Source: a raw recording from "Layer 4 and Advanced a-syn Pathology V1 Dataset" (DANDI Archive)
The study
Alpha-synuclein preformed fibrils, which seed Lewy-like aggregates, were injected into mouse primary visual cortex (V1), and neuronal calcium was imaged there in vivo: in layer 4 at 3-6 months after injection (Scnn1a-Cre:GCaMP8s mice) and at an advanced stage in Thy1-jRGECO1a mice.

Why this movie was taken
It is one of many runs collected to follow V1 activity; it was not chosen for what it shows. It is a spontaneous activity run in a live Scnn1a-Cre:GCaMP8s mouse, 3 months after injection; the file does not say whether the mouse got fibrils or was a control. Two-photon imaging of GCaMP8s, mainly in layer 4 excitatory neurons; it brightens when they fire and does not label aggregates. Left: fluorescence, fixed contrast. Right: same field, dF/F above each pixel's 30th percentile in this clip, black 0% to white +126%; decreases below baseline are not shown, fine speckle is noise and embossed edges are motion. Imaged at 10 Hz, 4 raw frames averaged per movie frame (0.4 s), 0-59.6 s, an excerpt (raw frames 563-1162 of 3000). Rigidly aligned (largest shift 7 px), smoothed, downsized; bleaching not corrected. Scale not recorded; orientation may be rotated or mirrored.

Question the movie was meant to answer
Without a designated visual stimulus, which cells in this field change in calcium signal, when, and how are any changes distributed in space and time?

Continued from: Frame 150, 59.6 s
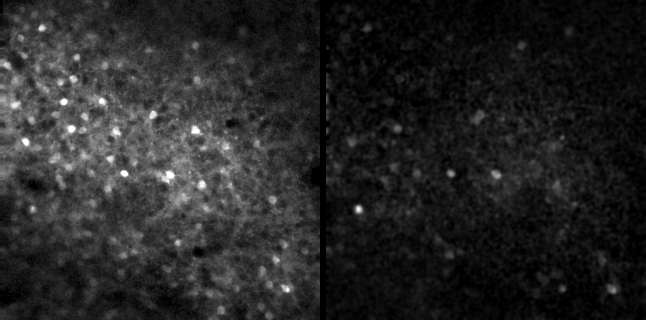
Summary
Layer 4 excitatory neurons in V1 combine thalamic and recurrent input. GCaMP8s reports the calcium that enters when they spike. Here activity stayed sparse: a few neurons fired at a time and the active set kept changing. A lower-band group faded by 4.4 s, then single cells took over. The central neuron was strongly raised from the start to about 19 s, with one brief dip near 8 s, and faded by about 22 s, as a lower-band neuron passed the scale maximum. The central cell probably fired again from 24.4 to about 31 s, briefly near 42 s, and from 55.2 s to the end. A different neuron, near the band's upper-edge vessel, fired in at least two bouts between 48.4 and 54.8 s. A left-band neuron dominated at 52.4–53.6 s, and the leftmost cell at 59.6 s. Between these bouts the network sank into lulls near 9.2, 26, 30 (the deepest), 36 and 56.8 s. The apparent surge at 22.4–23.6 s was mostly different cells moving into the imaging plane. Those near 21.2, 33, 40.8, 48 and 54.8 s kept the same cells, blurred by movement, while the field brightened. They may combine body movement with real neuropil activity, perhaps as arousal rose.

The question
The movie answers this partly. It shows clearly that signals rise in scattered single somata, mainly along the labelled band, on staggered schedules lasting from under a second to over ten. The contrast between 0.0, 21.2 and 59.6 s shows the turnover of active cells, and 28.8 and 42.0 s show how few remain raised in quiet periods. Close neighbours sometimes rise together but often separate. Field-wide changes are only partly resolved: at 22.8–23.2 s a depth shift replaces the cells, while at 40.8, 48.0 and 54.8 s blur cannot by itself explain light rising 7–15%. One minute, without behavioural records or known treatment, cannot reveal causes or any effect of alpha-synuclein pathology.

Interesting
1. The central neuron repeatedly holds a raised signal for seconds while its neighbours stay quiet, then falls silent from about 31 to 55 s apart from one brief response. It may receive persistent selective input or be unusually excitable; its fast fades make slow calcium clearance less likely. Repeated bouts are moderately certain; the cause is unknown. Targeted patch recording could separate these, and comparing fibril and control mice would test any link to pathology.

2. Adjacent neurons overlap without matching: two neighbours higher in the band peak together near 2.8 s, yet from 10 to 13 s one stays near 100% above baseline while the other stays below about 45%. This suggests partly shared input. Confidence is low to moderate, because neuropil contamination can mimic coupling. Neuropil-corrected pairwise correlations over the full run, plus paired recordings, would test it.

3. Light falls by about 15–30% across the whole field in several lulls (25–26, 29–31, 36 and 56.8 s), in quiet somata and vessel interiors as well as neuropil, while cells stay sharp. Refocusing is therefore unlikely. Reduced synaptic drive as arousal wanes, or a field-wide change in illumination or absorption, remain possible. Blood-related changes look too small: in GFP-labelled V1 layer 2/3 they averaged about 1% at locomotion onset [PMC12119086]. Confidence in a neural cause is low. Running and pupil tracking, a calcium-insensitive second fluorophore and volumetric imaging would distinguish them.

